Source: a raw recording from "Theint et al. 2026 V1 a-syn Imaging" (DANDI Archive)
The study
The authors inject Thy1-jRGECO1a mice in primary visual cortex (V1) with alpha-synuclein pre-formed fibrils, which seed aggregates, or a control solution, and image them awake through a cranial window over the following months.

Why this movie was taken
It is one of many recordings collected to compare spontaneous and visually evoked activity. It shows mouse 408, awake and head-fixed, 4 months after injection; the file does not say which injection. Two-photon imaging, upper layers of V1, 200 µm deep. jRGECO1a brightens in neurons and their processes when they fire; it does not report aggregates. Left: fluorescence. Right: rise above baseline (dF/F against each pixel's 30th percentile, 0 to +72%) in the same field; faint flickering grain is photon noise. By protocol, gratings drifting in one of 8 directions were shown to the opposite eye for 1 s, with 3 s of gray screen between; onsets and directions are not in the file. Excerpt of 59.6 s (raw frames 462-1061 of 1500, 10 Hz), 4 averaged per frame, so 0.4 s per frame. Pixels 1.1 µm. Rigidly aligned and smoothed; motion in depth and bleaching uncorrected. The clip was not chosen for its content and may be uneventful.

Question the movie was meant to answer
Which neurons in this field change in fluorescence while gratings are shown, when, and by how much?

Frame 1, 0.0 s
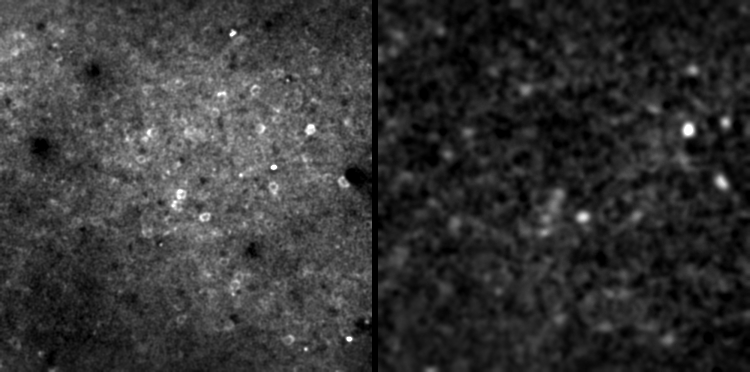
Layer 2/3 of visual cortex is moderately active at this moment: a few neurons carry strongly raised calcium above a neuropil that is itself mildly raised. The Thy1 promoter drives jRGECO1a mainly in excitatory pyramidal cells [PMC6181368]. Their bodies appear as small rings because the sensor fills the cytoplasm and largely spares the nucleus, while the haze between them is neuropil, the mesh of dendrites and axons. The dark gaps, including the large one beside a labelled cell, are probably blood vessels.

When a pyramidal cell spikes, calcium enters through voltage-gated channels and binds the sensor, which brightens within tens of milliseconds. In visual cortex of these mice the signal halves within about 0.11-0.18 s after a response [PMC6181368], so a cell that stays bright for longer than one frame is probably still spiking. Mouse V1 neurons are often direction- or orientation-tuned, so a given grating should recruit only a subset; running and arousal also change their firing. The wider study asks whether seeded alpha-synuclein alters such activity, but this animal's injection is unknown.

Three cell bodies stand clearly above baseline: one bright ring, the cell beside the vessel, and a ring near the centre, next to a fainter active cluster. The neuropil is about 8% above its baseline. Several very bright compact spots show no rise of their own; jRGECO1a is known to accumulate in lysosomes as bright, unresponsive spots [PMC4846379], so brightness alone does not mean firing. Whether these cells are answering a grating or firing spontaneously cannot be told from one frame.

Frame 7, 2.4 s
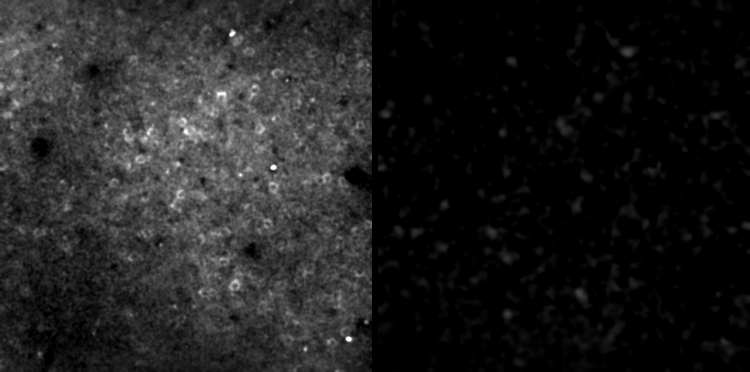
The active set of pyramidal cells turns over while shared activity drains away. The three cells active at the start lose half or more of their rise within 0.4 s, consistent with spiking having stopped while calcium was pumped out and buffered. At 0.8 s a ring-shaped neuron below the centre brightens to about 40% above its surroundings and holds that level until 1.6 s; that outlasts the sensor's own decay, so it probably kept spiking. A lower-left cell rises with it and peaks at 1.2 s. A cell above the centre joins at 1.6 s, and at 2.0 s one near the far edge and a neighbour of the vessel-side cell rise. All are near baseline by 2.4 s.

The neuropil falls from about 10% above baseline at 0.4 s to baseline by 2.4 s, which probably reflects less synaptic and axonal activity across the field. The vessels and the gaps left by unlabelled cells keep their outlines, so the changing set of visible rings does not need tissue movement: a cell that is dim at rest shows up when it fires. The staggered onsets show no clear common drive.

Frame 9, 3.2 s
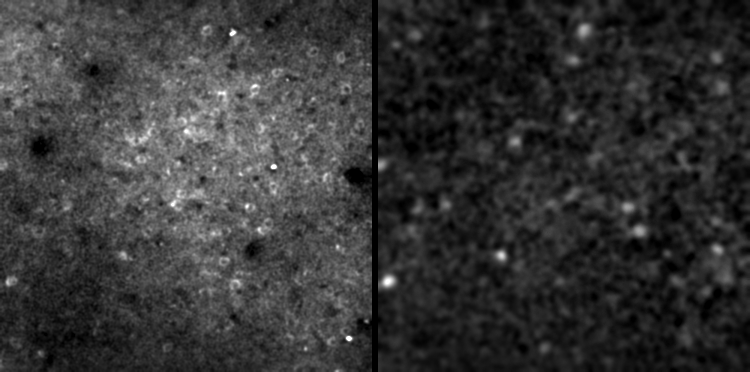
The cortex leaves its quiet spell: neuropil signal rises first on one side of the field by 2.8 s and then everywhere by 3.2 s, reaching about 10% above baseline, while a scattered set of cell bodies brightens. A ring beside one of the very bright spots is raised in both frames, so it probably fired across this period. Two cells to its left and below rise at 2.8 s and dim by 3.2 s, as four others brighten: two at the far left and lower left, the strongest in the field, and a pair near the vessel right of centre.

A shared input, such as a grating onset or a surge of arousal, could lift the neuropil and recruit scattered, tuned cells. The vessels and other dark gaps do not change shape, so cells appearing and fading here are better read as starting and stopping to fire than as moving through the focal plane. Why one side leads by up to 0.4 s is not clear from one event.

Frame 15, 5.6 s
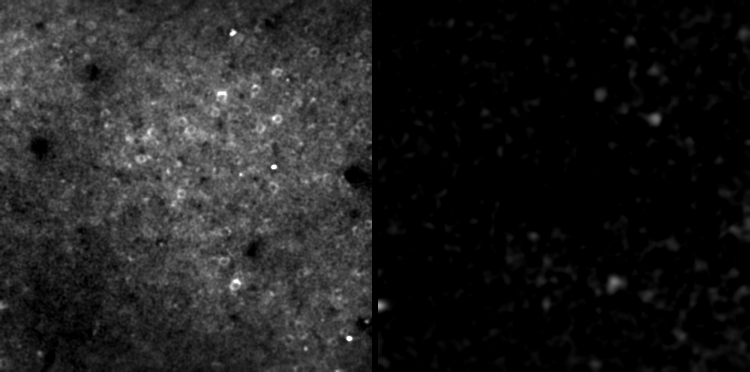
The cortex goes through a second, brief surge of shared activity and then falls almost silent, and two neurons repeat what they did one cycle earlier. After the first rise fades by 3.6 s, neuropil signal climbs again and peaks at 4.4 s at about 12%, most strongly in the lower right, then recedes. With gratings 4 s apart, two peaks 1.2 s apart cannot both be grating onsets; responses to the onset and the offset of one 1 s grating, or a change in arousal, remain possible.

As the neuropil settles, the ring-shaped neuron below the centre brightens at 4.8 s and stays raised through 5.6 s, exactly 4.0 s after it did so at 0.8 s. The lower-left cell that peaked at 1.2 s peaks again at 5.2 s, also 4.0 s later. That matches the grating cycle and is the first hint that single cells are locked to it, at a moment when the shared signal is falling. A cell near the right edge rises at 4.8 s, peaks at 5.2 s and is lost by 5.6 s. Two rings above and right of centre rise as the field goes dark, so they do not simply follow the neuropil.

The final drop within 0.4 s is not too fast for the sensor, which needs only 0.11-0.18 s to lose half its signal [PMC6181368].

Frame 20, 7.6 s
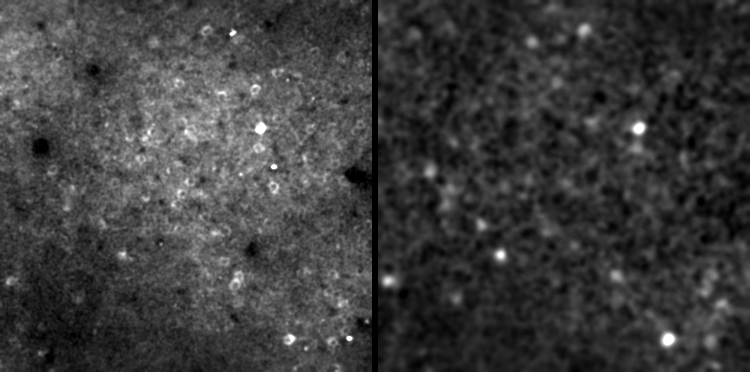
The cortex stays mostly quiet until 6.8 s, then enters a third surge in which a sparse set of pyramidal cells brightens far more than the neuropil. The ring below the centre is back near baseline by 6.0 s, while brief, weak rises elsewhere match no lasting event. At 6.8 s a cell left of and below the centre brightens and stays raised through 7.6 s, starting before the neuropil climbs at 7.2 s. A lower-right cell joins at 7.2 s and strengthens sharply, and a far-left cell rises in the same frames.

A ring above and right of the centre, visible throughout, flares within 0.4 s at 7.6 s, probably from a burst of spikes.

This surge comes about 4 s after the one at 3.2 s, and several of the same cells return with it: the far-left cell, the one left of and below the centre, and the ring beside a bright spot near the upper edge all rose at 3.2 s too. Reappearance of the same scattered cells after one grating cycle makes visual drive likely, though stimulus times are missing. They were dim between the surges, as expected of cells that fire little at rest.

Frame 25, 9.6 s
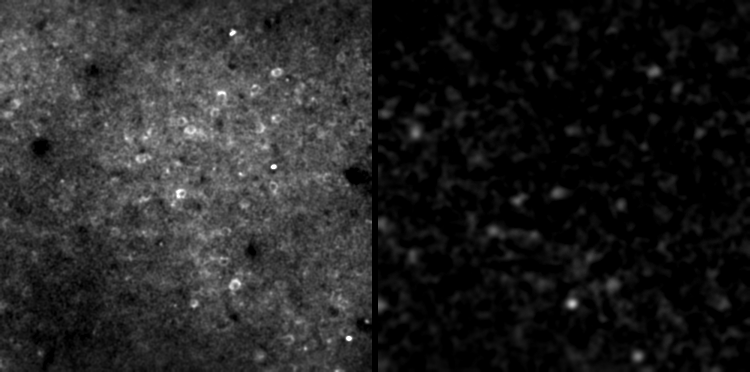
The third surge ends over about 2 s, and a different neuron fires as the cortex quiets. The lower-right cell keeps strengthening to 8.0 s, when it is more than 100% above its surroundings, weakens sharply by 8.4 s and is near baseline by 8.8 s. This roughly 1 s rise suggests sustained spiking rather than one brief burst. The ring above and right of centre loses most of its flare by 8.0 s, consistent with a shorter burst. Neuropil signal eases from 12% at 7.6 s to 6% at 9.2 s and then drops to baseline. Such a response would suit a 1 s grating, but the stimulus timing remains unknown.

At 8.8 s a small cell below the centre brightens, peaks at 9.2 s at about 70% and is still raised at 9.6 s, when the neuropil is darkest. It rises about 1.5 s after the surge began, as the ring below the centre and the lower-left cell did in the two earlier cycles, so some neurons seem to answer late in the cycle, perhaps to the end of a grating. The ring and the lower-left cell rise only weakly this time, as expected if each presentation has its own direction and they are tuned.

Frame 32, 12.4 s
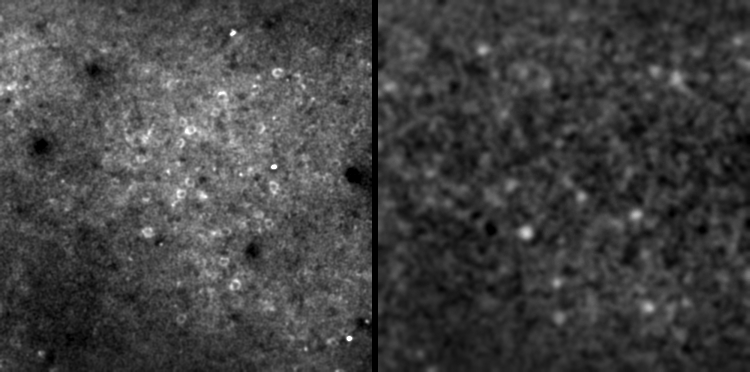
The cortex goes quiet, then enters a fourth surge in which one neuron leads the rise in shared signal. The small cell that ended the last surge is near baseline by 10.0 s. The cell above the centre, which also rose at 1.6 s, then brightens at 10.0 s and a little more at 10.4 s. It stays in view before and after, so it probably fired spontaneously or late in a stimulus cycle. By 11.2 s almost nothing is above baseline.

Neuropil climbs to 4% at 11.6 s and 14% at 12.4 s, probably reflecting synaptic and axonal activity across the field. A cell above the vessel right of centre rises at 11.6 s, peaks at 12.0 s at about 80% and weakens while the neuropil is still climbing, so its transient is not just the shared signal. A ring left of and below the centre appears at 12.4 s; it is dim at rest, so its appearance probably marks firing.

Surges near 3.2, 7.2 and 11.6 s now fit a 4 s grating cycle, and different cells lead each one, as tuned neurons would if the direction changes from one grating to the next. Arousal could still add to the size of each surge.

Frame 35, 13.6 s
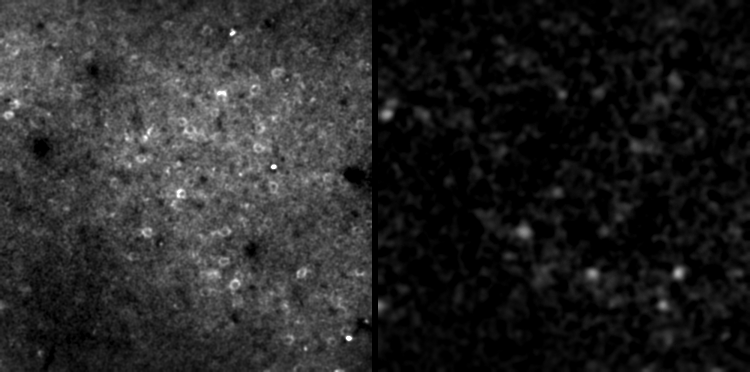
The fourth surge ends, but a few pyramidal cells in the lower right keep raised calcium after the shared signal has gone. Neuropil signal shifts toward that side at 12.8 s, weakens at 13.2 s and is near baseline by 13.6 s. The strongest cell there brightens at 12.8 s and climbs to nearly 50% above its surroundings by 13.2-13.6 s, as a weaker one below the centre also stays raised; a third joins at 13.2 s. The sensor loses half its signal in under 0.2 s in these mice [PMC6181368], so cells that hold their rise for 0.8 s are probably still spiking.

Their timing, more than a second after the surge began, is that of the small cell at 8.8 s and the ring below the centre at 4.8 s, so different cells may fill the same late slot after different gratings.

The ring left of and below the centre dims at 12.8-13.2 s and returns at 13.6 s, which could be two bursts. The lower-left cell flashes at 13.2 s. Taken alone it is too brief to interpret, but this is the cell that peaked at 1.2 and 5.2 s, so its peaks fall exactly 4.0 and 8.0 s apart, as expected of a neuron locked to the gratings.

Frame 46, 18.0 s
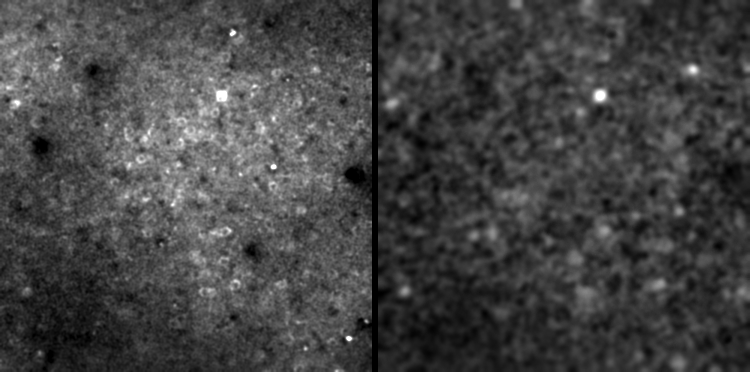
The cortex falls quiet apart from a brief neuropil rise at 14.8 s, then a fifth surge recruits a small group of pyramidal cells before shared activity rises again. The lower-right cells are near baseline by 14.4 s and almost nothing is raised at 15.2 s. At 16.0 s a neighbouring pair left of and above the centre, a ring just below the centre and a few others brighten, while neuropil rises mainly at the upper left. The central ring lingers weakly at 16.4 s as neuropil spreads, consistent with a short burst followed by calcium clearance.

The lower-left cell then brightens strongly at 17.2 s, 4.0 s after its last peak, to more than 80% above its surroundings, and is still raised at 18.0 s. It has now peaked at 1.2, 5.2, 13.2 and 17.2 s, each time about 1 s after the shared surge, so it is very probably driven by the grating cycle. By 18.0 s the cell above the centre has brightened until its body looks solid; its centre brightens in step with its rim, so a moderate burst in an already bright cell explains it.

The 16.0 s surge continues the 4 s cycle. The broader neuropil rise at 18.0 s, about 15% across the whole field, does not, so arousal or spontaneous activity probably contributes.

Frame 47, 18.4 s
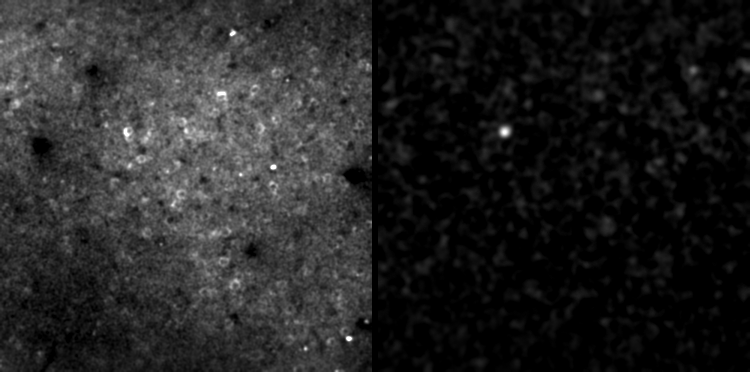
Shared activity collapses and a single pyramidal cell stands out against a nearly silent cortex. Neuropil signal drops from about 15% to near baseline within 0.4 s, while a ring-shaped neuron left of and above the centre brightens by about 60%. Its outline was faintly present at 18.0 s and its nucleus stays dark now, so a burst of spikes raising cytoplasmic calcium is the best reading. Its rise against the falling shared signal shows it is not simply following common drive. The same cell rose at 2.8 s, also when the neuropil was near its lowest, 15.6 s or close to four grating cycles earlier, so it may fire at a fixed late point in the cycle.

The cell above the centre is back to a bright edge with almost no rise above baseline. That speed is compatible with the sensor, which loses half its signal in under 0.2 s in visual cortex of these mice [PMC6181368], so a short burst that ended by 18.0 s is enough. The neuropil's fast fall can be read the same way, as synchronous activity that stopped together; a small change in depth would not darken tissue that is filled with processes above and below.

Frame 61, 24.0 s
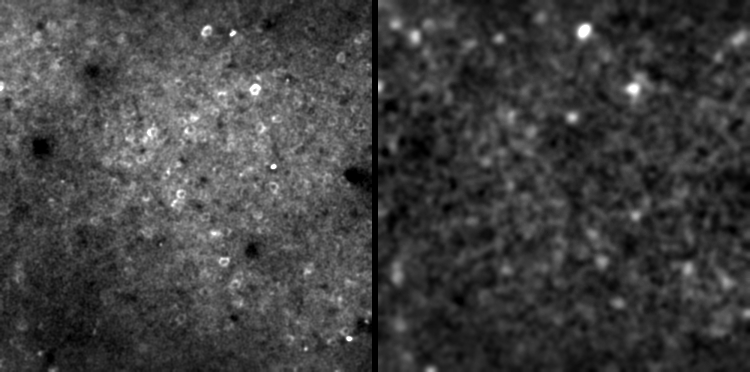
Shared activity dips, rises again on the 4 s cycle at 19.6 s with a strong group of cells, and then builds into a broad surge at 24.0 s. The lone cell from 18.4 s is near baseline by 19.2 s. At 19.6-20.0 s neuropil lifts by only about 7%, but the cell left of and below the centre flares by nearly 90%, and the far-left cell, the ring near the upper edge, one at the upper left and the bright ring active at the start join it. Three of these led the surge at 7.2-7.6 s, 12 s earlier, which suits tuned cells meeting a similar grating again. A modest shared signal therefore does not mean a weak response.

At 20.8 s the ring below the centre brightens and stays near 60% until 21.6 s while the neuropil fades. It did the same at 0.8 and 4.8 s, so it too is probably driven by the gratings, late in the cycle, rather than firing on its own. The lower-left cell rises with it.

Neuropil lifts from 22.8 s and reaches 13% at 24.0 s. Two cells then stand far above it: the ring near the upper edge, about 100% above its surroundings and also active at 3.2, 7.6 and 20.0 s, and one above and right of the centre, which lies above the cell that flared at 7.6 s and is a different neuron.

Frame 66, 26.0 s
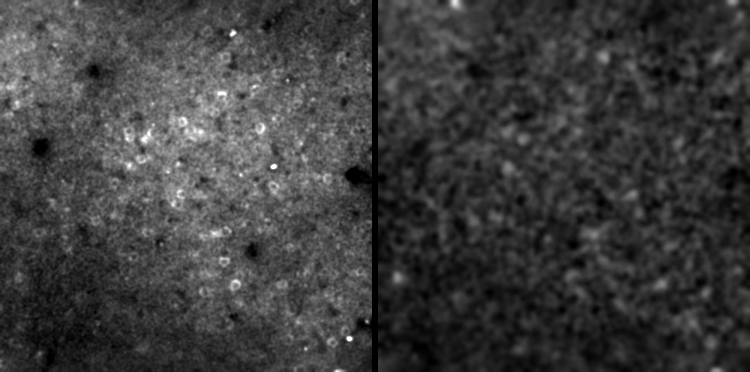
The surge does not end but holds for about 2 s: neuropil stays 10-16% above baseline from 24.0 to 26.0 s, first strongest at the lower right and by 26.0 s at the upper left, while the active cells change beneath it. Several cells around and right of the centre brighten at 24.4 s. Among them, the cell above the vessel right of centre, which led the surge at 11.6-12.4 s, is raised again 12 s later.

The two neurons that led the surge were probably spiking in bursts. The ring above and right of centre loses most of its rise by 24.4 s and the one near the upper edge by 24.8 s, yet both outlines remain.

One lower-right cell rises at 24.8 s and strengthens to more than 40% above its surroundings at 25.6 s. It is the cell that did this at 12.8-13.6 s, exactly 12.0 s or three grating cycles earlier, so it probably prefers a direction that has come round again. The lower-left cell peaks at 25.2 s, 8.0 s after its last strong peak.

A shared rise of 2 s outlasts both a 1 s grating and the sensor's decay, so a response to grating offset or higher arousal probably sustains it.

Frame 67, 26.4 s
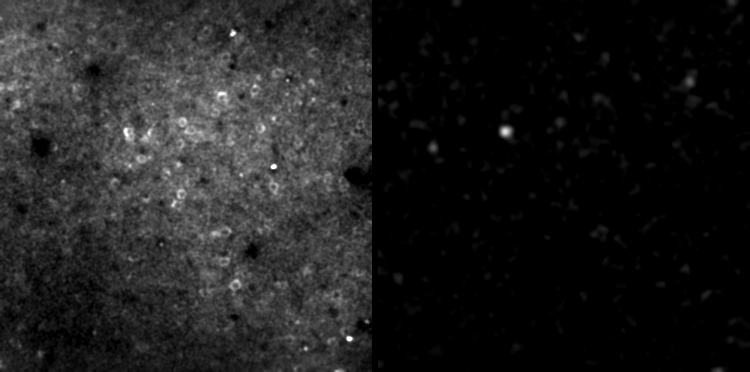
Shared activity falls from about 12% to baseline across the whole field within 0.4 s, while one pyramidal cell left of and above the centre rises by about 60%. Its ring was already visible at 26.0 s with a smaller rise and is brighter now, so a burst of spikes letting calcium into the cytoplasm is a reasonable reading. Two weaker rises, one near the vessel at the left and one toward the upper right, are too faint or new to call firing.

This is the cell that stood out at 18.4 s, again just as the neuropil collapsed, and that also rose at 2.8 s. The 8.0 s gap equals two grating cycles, so firing at a fixed late phase of the cycle is likely. The vessels and dark gaps look the same before and after the collapse, so a shift in depth is not needed to explain either change: the sensor loses half its signal in under 0.2 s in these mice [PMC6181368], fast enough for a shared input that simply stops.

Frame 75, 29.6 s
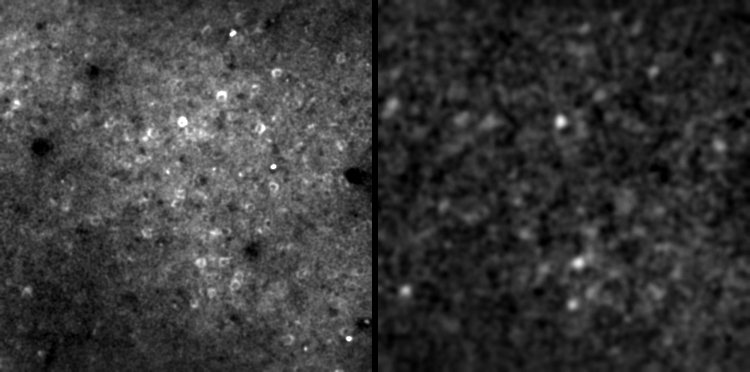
The cortex goes from near silence into a slow climb of shared activity, in which a few pyramidal cells brighten in turn, two of them on schedule. The cell left of and above the centre holds its rise at 26.8 s, when the neuropil is darkest, and is mostly spent by 27.2 s. Holding it for two frames favours continued spiking.

Neuropil is a few percent above baseline from 27.6 s and builds to about 10% at 29.6 s. The onset fits the 4 s cycle, but a climb of 2 s outlasts a 1 s grating, so a response to its offset or higher arousal may contribute.

Single cells at the lower left and lower right flash at 27.6 and 28.0 s. At 28.8 s the small cell below the centre flares to nearly 80% and fades through 29.2 and 29.6 s. This repeats, frame for frame, its transient of 8.8-9.6 s, 20.0 s or five grating cycles earlier, which is strong evidence that it answers the stimulus. The lower-left cell rises beside it and peaks at 29.2 s, 4.0 s after its last peak. A ring above the centre, visible throughout, then flares within 0.4 s, and another below the centre that was dim before brightens with it; both are probably spiking.

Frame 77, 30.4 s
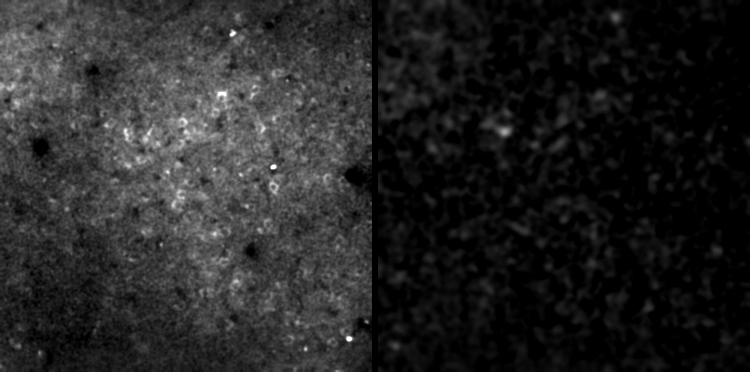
The climb of shared activity ends abruptly: neuropil signal is still about 11% above baseline at 30.0 s but falls to near baseline across most of the field by 30.4 s. Before that, different pyramidal cells take over. Both cells below the centre and the lower-left one fade by 30.0 s, as three others brighten in the lower right, left of and below the centre, and beside the right-hand vessel. All three are lost 0.4 s later. In visual cortex of these mice the sensor loses half its signal in under 0.2 s [PMC6181368], so short bursts that ended together with the shared input are enough to explain this.

The ring above the centre holds its rise through 30.0 s and then dims while its outline remains, so I still favour spiking there.

At 30.4 s the cell left of and above the centre rises again by about 40%. It has now done so at 2.8, 18.4, 26.4 and 30.4 s, always as the neuropil falls or lies low. The last three are 8.0 and 4.0 s apart, which fits a cell locked to a late phase of the grating cycle and responding after only some of the gratings, as a tuned cell would.

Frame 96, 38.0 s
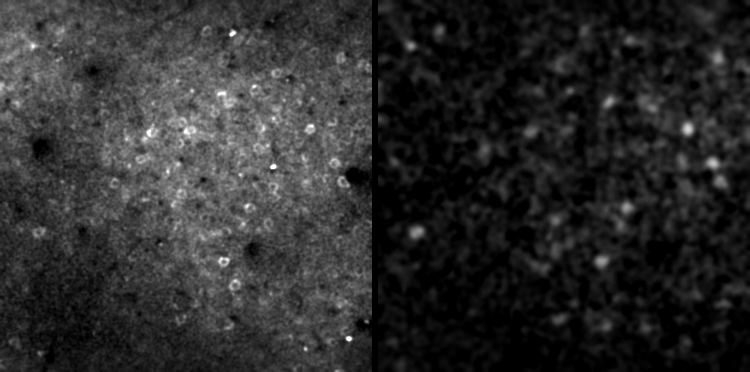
The cortex recruits a sparse group of pyramidal cells, falls silent, and then rises twice more. The cell left of and above the centre is still up at 30.8 s. At 31.2-31.6 s the ring above and right of centre flares, 24 s or six cycles after it did so at 7.6 s, with neighbours below and to its right; the cell left of and below the centre flares with it, as it did at 7.6 and 19.6 s. Neuropil rises by only 2-4%, so a handful of cells can respond strongly under a weak shared signal. By 32.8 s the flare is gone, while the ring below the centre begins a late rise lasting to 33.6 s, 12.0 s after its last clear one.

Almost nothing is raised at 34.8-35.2 s. The cell left of and above the centre does not reappear at 34.4 s, which fits a neuron tuned to some gratings and not others.

Neuropil then lifts at 35.6 s, peaks at 36.0 s at about 8% with several cells, and is gone by 36.4 s. The ring below the centre rises again at 36.8 s and the lower-left cell peaks at 37.2 s, 8.0 s after its last peak. A smaller, off-cycle rise follows at 38.0 s, mostly toward the right-hand vessel, where the bright neighbour from 31.2 s and two rings beside the vessel brighten, together with one at the lower left.

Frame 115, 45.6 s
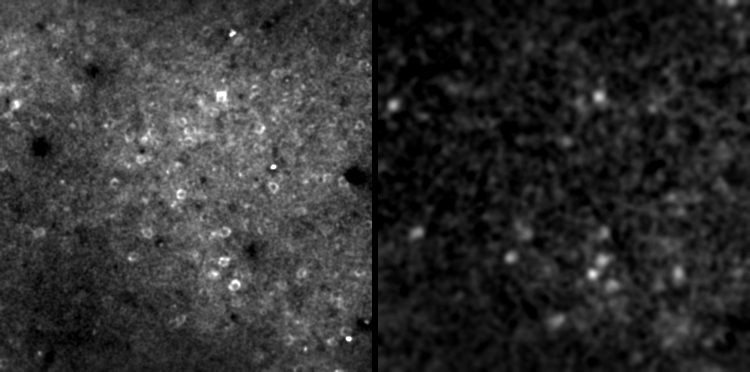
The cortex holds a modest shared rise to 41.2 s, falls silent by 42.8 s, then enters a new surge that passes between different pyramidal cells. By 39.2 s most of the cells active at 38.0 s have given way to others. Neuropil is then raised almost evenly at 40.4 s, as few cells stand out.

The small cell below the centre flares to 75% at 40.8 s and fades through 41.6 s, 12.0 s after its last such transient, and the lower-left cell peaks beside it at 41.2 s, 4.0 s after its own. Both keep their places in the cycle although the shared signal is modest.

At 44.4 s a lower-right pair flares; the stronger is the cell that fired at 7.6-8.0 and 35.6 s. A ring just left of centre also rises and is near baseline by 45.6 s, consistent with a burst followed by clearance. From 44.8 to 45.6 s the lower-right cell of 12.8 and 24.8 s is raised again, 20.0 s after its last response. At 45.2 s a cell left of and below the centre flashes by nearly 90% for one frame, and by 45.6 s a cluster below the centre has taken over. The lower-left cell is silent at 45.2 s, so it skips some gratings.

This onset, between 43.2 and 44.4 s, fits the 4 s cycle.

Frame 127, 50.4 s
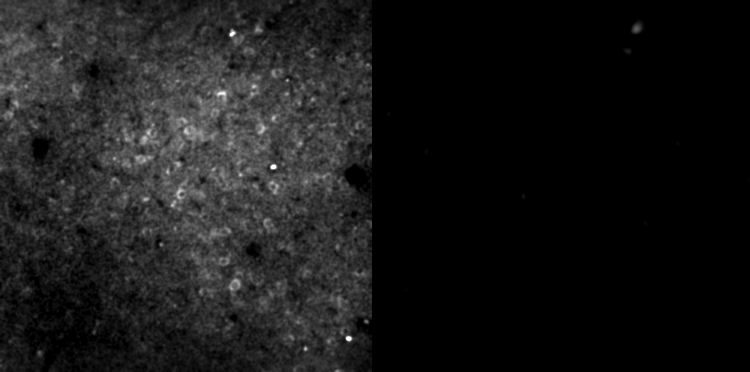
The cortex falls silent, enters another surge that changes hands between pyramidal cells, then reaches one of its quietest states. Shared signal is near baseline by 46.0 s. At 47.6 s a cell near the left edge flares alone; at 48.0 s neuropil lifts slightly, as a second upper-left cell and one below the centre join it. By 48.8 s the neuropil rise, about 6%, favours the lower right. The cell below the centre fades through these frames, consistent with a spike burst followed by calcium clearance.

A right-edge cell is raised at 48.8-49.2 s. The lower-left cell climbs from 48.8 s and reaches about twice its baseline at 49.2 s, 8.0 s after its last peak, then decays through 49.6 and 50.0 s. This is its strongest response so far, in a cycle when the shared signal is small, so its gain is not set by the neuropil.

The cell above the centre brightens again at 48.8 s until its body looks solid, and loses this by 49.2 s; its centre and rim brighten together, which suits a short burst in a bright cell.

The 48.0 s onset fits the 4 s cycle. By 50.4 s only a small spot near the upper edge remains raised, too new to call firing.

